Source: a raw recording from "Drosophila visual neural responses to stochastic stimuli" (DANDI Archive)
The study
The authors image neurons of the motion-detection circuit in the optic lobe of living fruit flies during visual stimulation. They alter ion channel expression in single cell types to ask how the timing of excitatory and inhibitory inputs bears on the speed tuning of motion detection.

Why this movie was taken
It is one of many recordings collected to measure visual responses of individual cell types, with and without manipulation. This is a female control fly (Mi1_GC6f), no manipulation listed. Mi1 neurons, excitatory medulla inputs to the direction-selective T4 cells, carry GCaMP6f, which brightens as calcium rises. Two-photon imaging, 930 nm excitation; one greyscale fluorescence panel. The 59.69 s excerpt comes from the middle of a longer session (raw frames 7965-8744 of 11576). Four raw frames are averaged per movie frame, about 0.31 s apart assuming 13 Hz (a series header says 3 Hz, taken as an error), so faster changes are blurred. Lightly smoothed, fixed contrast, enlarged 2x; apparently already motion-corrected, so jumps or black margins may be artefacts. Stripes or uniform flicker are probably stray stimulus light. Stimulus identity and timing, scale and orientation are not recorded; no structures are labelled. The clip was not chosen for its content.

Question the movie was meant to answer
Does calcium-dependent fluorescence in Mi1 neurons of a control fly change over time during a visual stimulation session, and if so where and when?

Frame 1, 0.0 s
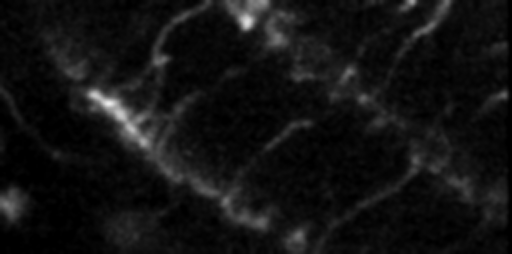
Mi1 neurons are columnar cells of the medulla, one per visual column, so together they map the fly's view of space. In other work, L1 cells release glutamate onto inhibitory chloride channels (GluClα); when light increases, L1 hyperpolarises, that inhibition lifts and Mi1 depolarises. This synapse is not the whole mechanism, because Mi1 keeps its ON response when GluClα is lost from Mi1 alone, and GABA acting through Rdl also contributes (PMC6845231). Mi1 then excites T4 dendrites in layer M10, probably with acetylcholine, as one of several inputs (PMC5435463). Mi1 arborises mainly in layers M1, M5 and M9-10, joined by a slim axon.

That layout fits this plane: two roughly parallel bands of arbors run across the neuropil, with thin Mi1 neurites spanning the dark space between them. The brighter band is probably M1 and the opposite one M5. On the brighter band's outer side lie blurred rounded profiles, one with a faint process running toward the band, much like out-of-focus cell bodies with their fibres; other neurites run on past the opposite band, as axons bound for M9-10 would. Most neurites look broken because the optical section catches only part of each.

GCaMP6f is brightest in a beaded stretch of one band, perhaps a few neighbouring columns' arbors, while the rest of that band and the opposite one are dimmer. One frame can't tell raised calcium from dense membrane or strong expression. The coming minute tests whether these arbors brighten and fade, and whether neighbouring columns do so together or in sequence.

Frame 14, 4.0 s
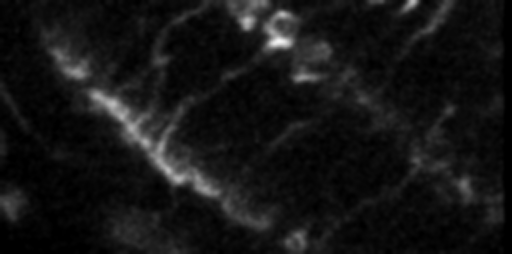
Different Mi1 columns appear to change calcium in opposite directions. The stretch that began brightest loses GCaMP6f signal until about 1.8 s and recovers only partly, so its initial brightness was probably not just dense membrane or strong expression. By 2.8 s the adjoining arbors have brightened, along with the neurite leaving them and a ring-like arbor where that neurite meets the opposite band. These probably belong to one Mi1 cell whose calcium has risen in both layers, as expected if depolarisation spreads through it. A neighbouring arbor in the ring's band follows by 4.0 s.

Meanwhile, neurites and arbors farther along the bands fade. Local light increments and decrements reaching different columns through L1 could do this, but the stimulus is unknown. A registration shift appears around 2.8 s, so a small focus change may contribute.

The broken neurites I blamed on the optical section may also reflect low calcium: one has become nearly continuous as it brightened.

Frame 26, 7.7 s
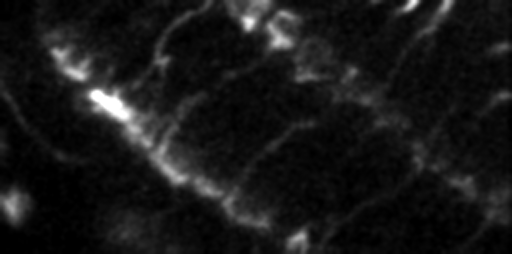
One local group of Mi1 arbors goes through two calcium rises, and the arbor across the small gap goes through both with it. GCaMP6f in the stretch nearest one end of the brighter band climbs from 4.0 to 5.2 s, falls to a low at 6.8 s, then jumps by 7.1 s and is still bright at 7.7 s. It saturates the display, so I can't compare its peaks. The arbor across the gap roughly doubles at the first rise, and its second reaches about nine tenths of the first, so the two probably share drive.

The neighbouring cell differs: its foot stays level during the first rise. It does sag with the stretch near 6.8 s, as do the ring-like arbor and the arbors beside it, while the next cell along the band does not. The second fall and rise may therefore reflect input common to several columns, and a uniform brightness change doesn't easily explain the pattern.

Repeated light increments, each lifting L1's inhibition, could drive such rises, with calcium clearance allowing the fall between them; spontaneous activity remains possible.

Another neurite becomes traceable down to the band by 6.5 s, and its foot sharpens without strong brightening. The sample edge also shifts, so focus may be responsible, which weakens my earlier suggestion that broken neurites signal low calcium.

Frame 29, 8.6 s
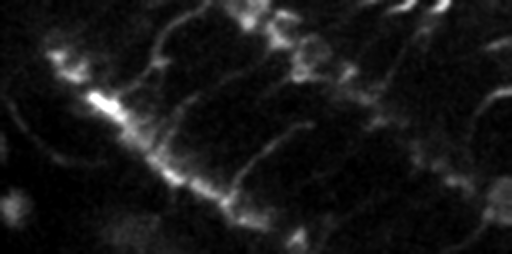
The tissue probably shifted slightly through the focal plane between 7.7 and 8.0 s, so not all of this interval's brightening can be read as Mi1 calcium. The long, thin neurite reaching from the opposite band almost vanishes in one step, while another lengthens into an arc and a rounded profile appears beside it; all three changes then persist. Calcium would hardly redraw the visible course of several neurites at once.

Within that new plane, a slower and more credible change remains. The saturated stretch contracts modestly through 8.6 s, perhaps as calcium is cleared after its second rise. Farther along the same band, one arbor brightens at 8.0 s and the next at 8.3 s, along with the foot of a neurite that becomes clearer. A light increment reaching neighbouring columns in turn could produce that order, but one step coincides with the shift, so I wouldn't yet call it a travelling response.

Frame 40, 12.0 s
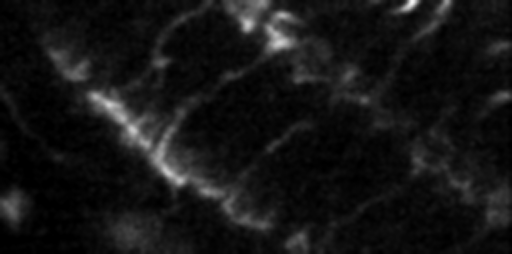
Calcium falls in several Mi1 arbors while the neighbouring Mi1 cell stays active. Apart from a brief dip at 8.9 s, the saturated stretch holds its GCaMP6f signal until about 9.8 s, weakens through 11.4 s, then drops sharply by 12.0 s. The arbor across the small gap fades too. So does a patch farther along the band, together with the arbor beside the ring-like one in the opposite band; those two were bright together at 9.2 s and may be another cell's arbors. GCaMP6f half-decays in about 0.4 s in fly motor terminals (PMC4846379), so the stretch's long plateau suggests calcium entry continued and then waned. My reading of clearance already under way at 8.6 s was premature.

The neighbouring cell's foot and ring-like arbor hold a steady, raised signal through these falls. Its neurite becomes easier to follow from about 9.2 s and by 12.0 s is nearly continuous into the opposite band, which supports one Mi1 cell kept depolarised across both layers rather than a fresh rise. The following neurite and its foot fade after about 10 s.

Different outcomes in adjacent columns fit local light steps, in which some columns lose excitation while another keeps it, though the stimulus is unknown. Distant neurites also change visibility, so some focus drift may contribute.

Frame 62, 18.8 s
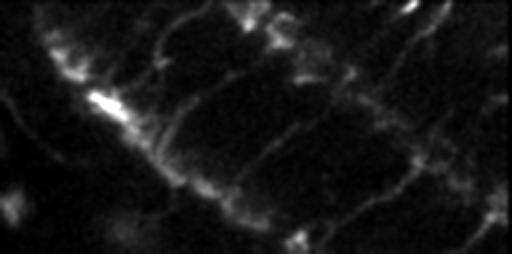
Calcium returns to the Mi1 group that fell silent, while the neighbouring Mi1 cell loses its signal. In the formerly saturated stretch, GCaMP6f stays low through 14.2 s, jumps by about half at 14.5 s, then fluctuates with dips at 15.1, 16.6 and 18.2 s before saturating by 18.8 s. The jump at 14.5 s is shared by the arbor across the small gap, the patch farther along and, more weakly, the active cell's foot, but not by the cell two along, so input common to neighbouring columns is more likely than a uniform brightness change. The final rise is strongest in the stretch: the arbor across the gap only regains its 17.5 s level.

The neighbouring cell's neurite and foot stay bright until 15.4 s, then fade, along with its arbor in the opposite band. This loss in both layers again fits one cell, perhaps as inhibition returns in its column.

Much farther along, another neurite and its junction with the opposite band brighten to a peak near 15.1-15.7 s, dim by 17.5 s and partly brighten again by 18.8 s. At the far edge of the field, an arbor and the neurite leading to it begin a slow rise from about 17 s. These could be separate columns responding, although focus may contribute.

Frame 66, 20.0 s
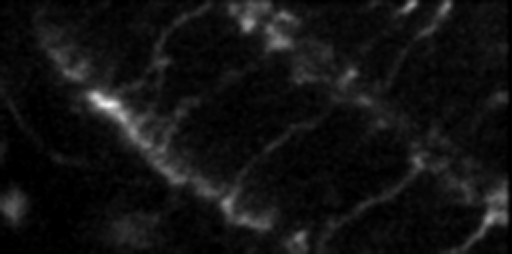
Calcium falls in the Mi1 group that had just peaked, while another Mi1 cell farther along the band has a small, brief rise. GCaMP6f in the saturated stretch fades step by step from 19.1 s. The arbor across the small gap declines alongside it and is dim by 19.7 s, so these arbors may be losing a shared drive. The saturated peak lacks the long plateau of the earlier rise, which suggests that strong excitation lasts for different times on different occasions. Saturation hides the start of the decay, so I can't time clearance.

The neurite that had faded by 12.0 s, two along from this group, brightens from 19.4 s and is nearly continuous at 19.7 s. Its foot and a spot near its far end brighten with it, and all three fall back by 20.0 s, again fitting one cell briefly active across both layers. The neurite between it and the fading group dims further. Staggered light steps could produce this pattern, although slight focus drift may help reveal the neurite.

The arbor and neurite at the far edge of the field keep brightening while the stretch fades, so columns there are probably following a different, slower input.

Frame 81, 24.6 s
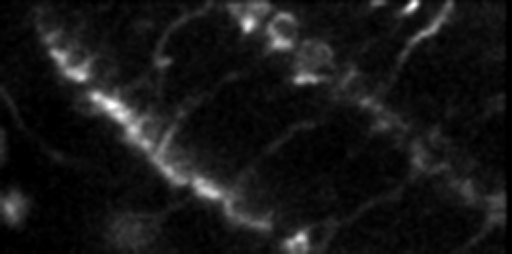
Calcium probably rises across many Mi1 columns almost together, after a quieter spell in which only a few columns responded. From 20.0 to 21.5 s GCaMP6f fades along most of the brighter band, and the neurite two along from the formerly saturated stretch dims. The far-edge arbor and its neurite instead stay bright until about 22.5 s. The isolated arbor beyond the band's end brightens from 20.9 s, saturates by 22.2 s and falls by 23.7 s. The long neurite ending near it barely follows; instead a different arbor in the opposite band, toward which a fainter neurite leads, brightens and dims with it, so that arbor is probably the isolated one's partner in the other layer.

Between 24.0 and 24.6 s, the arbors on both sides of the small gap, a patch farther along and the neighbouring cell's neurite and foot all brighten. The ring-like arbor and the one beside it in the opposite band join in, and the foot two along starts to rise as well. A light increment spanning several columns could relieve inhibition in all of them. The sharper outlines suggest focus contributes, but the distant neurite and far junction remain dim, so a uniform brightness change is unlikely.

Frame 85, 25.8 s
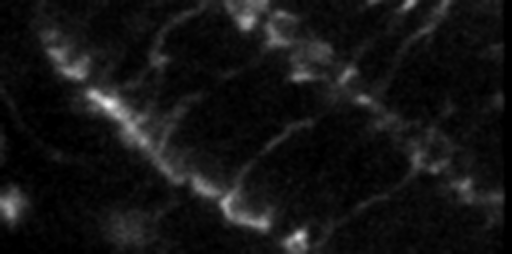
The widespread Mi1 calcium rise gives way to a decline in most of the same columns, while the cell two along from the formerly saturated stretch stays active. GCaMP6f in that stretch peaks at 24.9 s, its saturated core shrinks from 25.2 s, and by 25.8 s the stretch is clearly dimmer. The arbor across the small gap and the patch farther along fade too, so these columns may be losing a common drive, perhaps as inhibition returns.

The cell two along had begun to brighten with the others; its foot, its neurite and a spot in the opposite band climb to 25.2 s and then hold, so by 25.8 s it stays bright beside dimming columns. It therefore seems to share the onset of the joint excitation but not its end, as expected if its column's light or inhibition changed later. It is not simply switching on as the stretch fades.

The neighbouring cell's neurite and foot flicker, with a second peak at 25.2 s, before weakening. At 25.8 s the ring-like arbor's outline breaks up and a distant neurite sharpens, so a slight focus shift probably exaggerates the last step.

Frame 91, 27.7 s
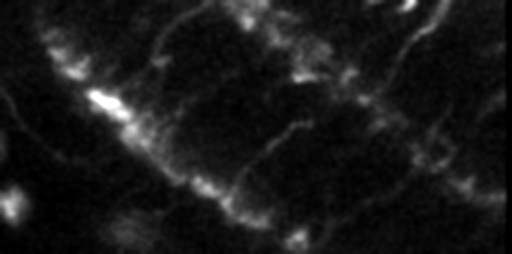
Calcium rises again in the Mi1 stretch that had just declined, and several other arbors rise with it. Its GCaMP6f signal recovers from 26.2 s, reaches saturation in a small core by 26.5 s, holds through 27.4 s and spreads within the stretch at 27.7 s, about half brighter than at 25.8 s. The arbor across the small gap, the band just beyond the stretch, and the patch farther along gain about a third, and the arbor beside the ring-like one gains about half, so these columns probably share drive again. The build-up over more than a second suggests sustained or repeated excitation rather than one brief event. In other work Mi1 answers a light step with a peak that decays to a lasting plateau within 2 s (PMC6845231), so a maintained increment could contribute.

The neighbouring cell takes little part: its foot and neurite stay low. The cell two along keeps a bright neurite while its foot and the arbor beyond dim only slightly, so its activity overlaps the stretch's instead of alternating with it.

A neurite continuing past the opposite band brightens from 26.2 s, possibly another Mi1 cell becoming active. The far junction weakens at 27.4 s, when focus may also have changed.

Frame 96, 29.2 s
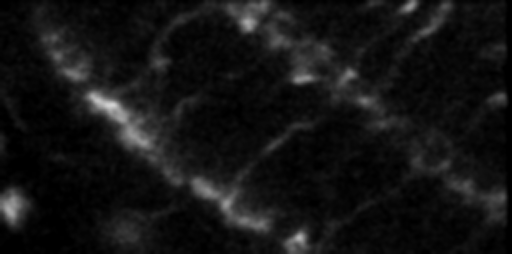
Calcium falls in the Mi1 stretch, ending an excitation of roughly two seconds. Its saturated GCaMP6f core persists at 28.0 s, shrinks at 28.3 s and is gone by 28.6 s. A partial rebound at 28.9 s is lost again by 29.2 s. I wouldn't call that rebound a second response, because it lasts a single frame and thin neurites elsewhere appear and vanish in the same alternation, which suggests small focus jitter. The net decline is larger than this flicker. The arbor across the small gap loses nearly half its signal, and the patch and the arbor beside the ring-like one lose about a quarter. Columns that rose together are therefore falling together, as expected if they lose a common drive, perhaps as inhibition returns.

The cell two along keeps its neurite and foot bright throughout, so it does not simply alternate with the stretch. The neurite continuing past the opposite band dims from 28.6 s, possibly as its own calcium falls. The distant neurite becomes easier to trace while its junction fades, more likely a focus effect than a calcium rise.

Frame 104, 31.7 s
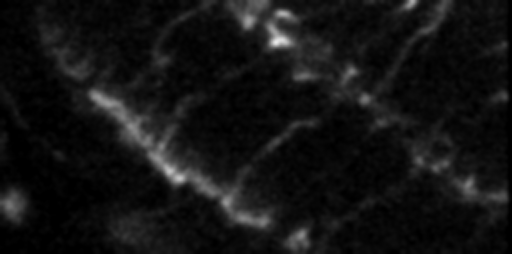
A Mi1 cell that had been quiet becomes active in both layers, while calcium in the formerly saturated stretch continues to decline. That stretch loses GCaMP6f signal gradually from 29.5 to 30.8 s, as does the arbor across the small gap, consistent with drive that has been withdrawn and calcium being cleared. By 31.4 s, the neighbouring cell's foot and its arbor in the opposite band have both brightened; they brighten further by 31.7 s, as its connecting neurite becomes traceable most of the way between them. Paired rises at the two ends fit depolarisation spreading through one cell, perhaps after a local light increment lifted L1's inhibition in its column. I can't tell which layer leads.

The cell two along keeps its neurite and foot visible, so its activity doesn't exclude its neighbour's. The distant neurite becomes traceable again from 29.5 s while its junction stays modest, so focus may contribute there. Focus alone would not readily explain matched brightening at the neighbouring cell's two ends.

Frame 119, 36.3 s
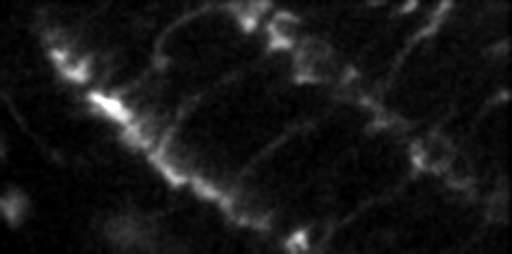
Calcium rises again in the formerly saturated Mi1 stretch and the arbor across the small gap, after the neighbouring cell's response has ended. That cell's foot and opposite-band arbor lose GCaMP6f signal together by 33.2 s and recover together from 34.5 s, which strengthens the case for one cell active in both layers. The stretch creeps up from 33.8 s, steps up at 34.5 to 34.8 s, eases by 35.1 s, then saturates at 36.3 s. The arbor across the gap follows the same steps, so these two probably share drive this time, perhaps two light increments lifting inhibition.

The cell two along dims in its neurite, foot and the band beyond, its foot losing about a third of its signal between 32.0 and 32.8 s and staying low to 36.3 s. That loss comes before the stretch's rise, so the two need not be linked.

By 34.8 s the far junction and the isolated arbor have brightened together, and the long neurite has become clearer. Since most columns step up at that moment, this coincidence does not show that they form one cell, and focus may help reveal the neurite.

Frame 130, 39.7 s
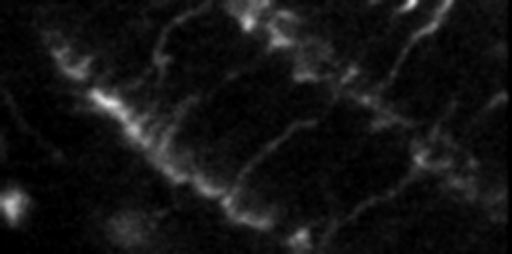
Mi1 arbors at opposite ends of the band lose calcium almost together, after about two seconds of sustained excitation in the formerly saturated stretch. Its GCaMP6f signal stays saturated from 36.3 s, spreads widest at 38.2 s, contracts by 38.5 s and is much weaker by 38.8 s, with one partial rebound at 39.4 s. The isolated arbor is bright between 36.6 and 38.2 s and dim by 38.8 s. The arbor across the small gap rebounds at 38.2 s and then fades, and the neighbouring cell's foot and ring-like arbor weaken by 39.7 s. Separate columns may be losing a common drive, such as when a light decrement restores inhibition, although small focus shifts could add to the step at 38.2 s.

The cell two along joins late: its foot and neurite brighten from 37.2 s, peak near 38 s while the stretch is saturated, and dim by about a quarter at 39.1 s. It had stayed low for about four seconds before this, so here it shares both the height and the loss of the joint excitation, and its neurite only remains traceable at 39.7 s. The long neurite stays clear as the isolated arbor fades, which favours separate cells.

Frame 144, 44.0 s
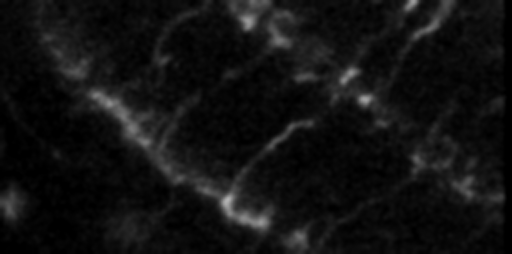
Calcium rises strongly in the Mi1 cell two along while the formerly saturated stretch stays quiet. That cell's GCaMP6f signal first weakens, with its foot and neurite dim by 41.8 s. By 42.5 s its foot, the arbor beyond it and two spots in the opposite band brighten together, and the neurite follows to a clear peak by 43.4 s, held at 44.0 s. This is the clearest sign yet of one cell active in both layers, perhaps after a light increment lifted inhibition in its column.

A thin process in line with it emerges past the opposite band by 43.4 s. If it belongs to the same cell, that band is not where the cell ends. It is then probably M5, with the axon continuing toward M9-10, since the profiles resembling cell bodies lie beyond the other band.

The stretch decays until about 41.2 s and then holds low, as expected if its drive has been withdrawn. The patch just before the active foot brightens slightly at 40.3 s but fades as the foot rises, so it probably belongs to another column. Focus alone would not produce these opposite changes.

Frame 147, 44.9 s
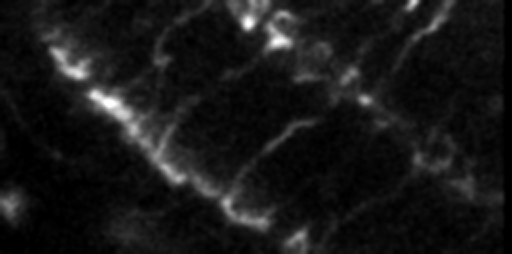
Calcium rises again across the Mi1 columns near the formerly saturated stretch, ending about three seconds of quiet there, while the cell two along stays active. GCaMP6f in the stretch rises by 44.3 s, pauses at 44.6 s and saturates in a small core at 44.9 s, about double its level at 44.0 s. The arbor across the small gap brightens too, mostly in the last step. The neighbouring cell's foot and lower neurite strengthen by 44.6 s, and the ring-like arbor toward which that neurite runs climbs through the interval to about twice its starting signal, again a rise in both layers.

This resembles the joint rise at 24.6 s and fits a light increment covering several columns and lifting inhibition, though the stimulus is unknown. Sharper outlines at 44.9 s suggest that focus exaggerates the final step. Meanwhile the cell two along, already excited, hardly changes: its neurite and opposite-band spots hold steady, and its foot is only about a tenth lower at 44.9 s than at its 44.6 s peak. The far junction also stays level, so the increase is not uniform across the plane.

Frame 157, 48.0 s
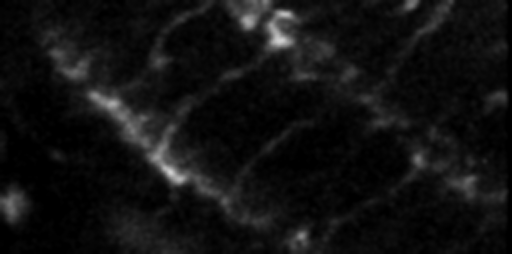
Calcium rises a second time in the formerly saturated Mi1 stretch and then falls, while the neighbouring cell stays active. GCaMP6f in the stretch drops by 45.2 s, is lowest at 45.8 s, jumps at 46.2 s, builds to a larger saturated core at 47.4 s, then loses nearly half its signal between 47.7 and 48.0 s. The arbor across the small gap follows weakly. The neighbouring cell sags when the stretch jumps, then its foot and neurite brighten by 46.8 s, as does the ring-like arbor at its far end, and at 48.0 s they remain bright along a nearly continuous path. This again fits one cell depolarised across both layers. Its column may keep inhibition lifted after inhibition returns to the stretch.

The cell two along loses signal gradually in its foot, neurite and opposite-band spots, as expected if its earlier excitation has ended.

In the last step the arbor across the gap, the patch farther along and the arbor beside the ring-like one fall together with the stretch, so several columns probably lose a common drive. Crisper distant neurites suggest a focus shift may exaggerate this, but the neighbour loses less than a tenth, which argues against a general loss of signal.

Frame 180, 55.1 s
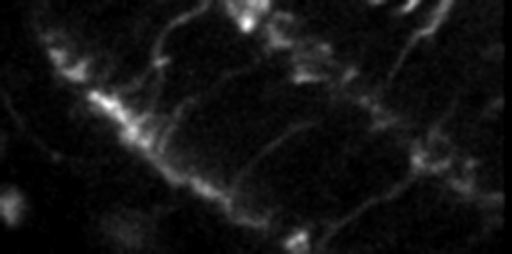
Calcium falls in the neighbouring Mi1 cell and later rises again in the formerly saturated stretch. The neighbouring cell's foot, neurite and ring-like arbor stay bright until 49.2 s, then lose GCaMP6f signal, clearly by 50.5 s at the foot and by 53.8 s at the ring. Loss at both ends again fits one cell repolarising, perhaps as L1's inhibition returns.

The stretch has a smaller rise at 49.2 s, fades through 52.6 s and is bright again at 55.1 s, joined by the arbor across the small gap. A spot in the opposite band, near where the stretch's own fine neurite heads, is already bright at 53.8 s. It may be the same cell's other arbor, or a separate column responding earlier.

The far junction brightens around 52.6 to 53.8 s, then dims as the stretch rises, so the columns are not simply sharing one signal. Sharper neurites and a shifted sample edge at 55.1 s suggest that focus exaggerates the last step.

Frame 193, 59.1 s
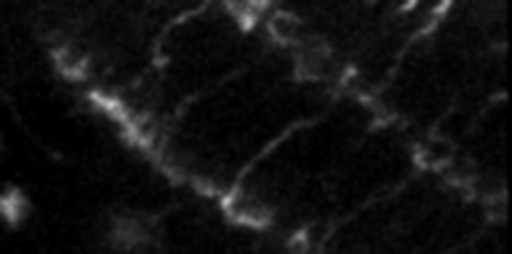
Calcium rises again in the Mi1 cell two along, while sustained excitation in the formerly saturated stretch wanes. The stretch's saturated GCaMP6f core is largest at 56.6 s, disappears at 57.5 s, returns smaller from 57.8 to 58.8 s, and is gone by 59.1 s, so the drive to this column may be uneven rather than one steady plateau. The cell two along starts faint, brightens in its foot from 56.6 s, peaks with its neurite and opposite-band spots near 57.5 s, dips by almost a third at 58.2 s and is nearly continuous between the bands at 59.1 s. This repeats its earlier pattern of activity in both layers, and its rise overlaps the stretch's excitation, so the two are not strict alternates. The patch just before its foot fades, as does the arbor beside the ring-like one, supporting a separate column for that pair.

The isolated arbor peaks briefly at 57.2 s while the long neurite and far junction weaken, again favouring separate cells.

Over the minute, Mi1 calcium changes repeatedly and largely column by column, as local light steps could produce. Without stimulus timing, spontaneous activity remains possible, and focus shifts blur the smaller changes.

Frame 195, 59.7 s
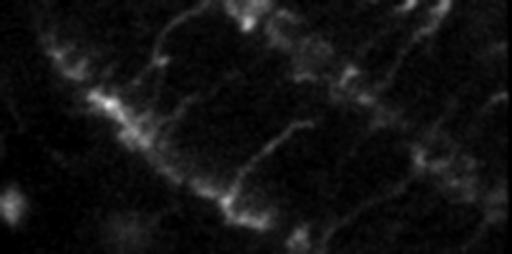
Mi1 calcium changes little in this last half second, and no new response can be claimed. In the formerly saturated stretch, GCaMP6f eases slightly at 59.4 s, then one small spot brightens at 59.7 s; the arbor across the small gap follows the same dip and partial return. That spot could be the start of another local rise, but a single frame can't separate it from focus jitter.

Focus probably did shift. The cell two along loses sight of the far part of its neurite while its foot dims only slightly, and the neighbouring cell's neurite fades and partly returns. The fine neurite above the stretch now appears to fork below a small swelling, with faint branches heading toward the band. This supports its belonging to a cell that arborises in or beside the stretch, though overlapping neurites could look the same.

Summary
Mi1 cells carry brightness signals from each visual column to T4. In other work, a light increment hyperpolarises L1, and relief from glutamatergic inhibition, together with GABA acting through Rdl, lets Mi1 depolarise (PMC6845231); calcium enters and transmitter, probably acetylcholine, is released. Here GCaMP6f reports calcium in arbors of two medulla layers, probably M1 and M5, and the neurites between them.

Calcium rose and fell repeatedly, often in different columns at different times. One stretch of arbors stayed active until about 11.4 s, fell at 12.0 s while a neighbouring cell held its signal, and peaked again at 18.8 s. An isolated arbor and a cell at the field's far edge were active near 21-22 s while the rest was quiet. Many columns rose together at 24.6 s, and the stretch rose again around 27 s with the arbor across the gap and a patch farther along. After a sustained rise at 36.3-38.5 s, it was quiet while the cell two along became strongly active at 42.5-44.6 s. Joint activity returned at 44.9 s, and another uneven rise in the stretch ended by 59.1 s. Local light steps could drive this, but spontaneous activity remains possible. Focus shifts contribute to several abrupt changes.

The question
Partly. Mi1 calcium-dependent fluorescence does change over time. The stretch saturates at 18.8 s, is dimmer at 29.2 s and low at 44.0 s, when the cell two along is bright in its foot, neurite and opposite-band spots. Different changes within one plane argue against stray light or uniform focus drift as the whole explanation. Some rises are local, such as that at 42.5-44 s; others span several columns, as at 24.6, 36.3 and 44.9 s. The movie cannot show that vision caused them, because stimulus timing is missing. Saturation hides true peaks, frame averaging blurs onsets, and focus makes changes around 8.0 and 59.7 s unreliable.

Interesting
1. The stretch's activity lasts for different times: seconds near 8-11, 36-38 and, less evenly, 55-59 s, but a brief saturated peak at 18.8 s. This could reflect light history or varying inhibition: in other work GluClα mainly supports Mi1's peak and Rdl its plateau (PMC6845231), and GABAergic C2 feedback sharpens Mi1's timing (PMC13211874). I am moderately sure of the difference, less of its cause, since several cells may share the stretch. Repeating one stimulus sequence with unsaturated imaging, with and without C2 output, would test it.

2. Arbors in the two bands change in matched pairs, suggesting depolarisation that spreads through one cell. The cell two along brightens in both bands and its neurite (42.5-44.0 s; foot and main spot correlate at 0.92 over the minute), the neighbouring cell's foot follows its ring-like arbor (0.94), and the patch follows the arbor beside the ring (0.90), all without a lag longer than one frame. I am fairly confident of the co-activation, less of cell identity. Labelling single Mi1 cells and scanning both layers quickly would show whether calcium rises together in each.

3. Nearby columns sometimes rise together (24.6 s) and sometimes differ (44.0 s). The stretch, the arbor across the gap and the patch share many frame-to-frame changes, in which the cell two along hardly takes part. This could mean changing spatial scales in the stimulus, or lateral or state-dependent influences, with some shared motion. I am only tentatively confident. Receptive-field mapping, then comparing correlations in darkness and during replayed stimuli, would separate these.

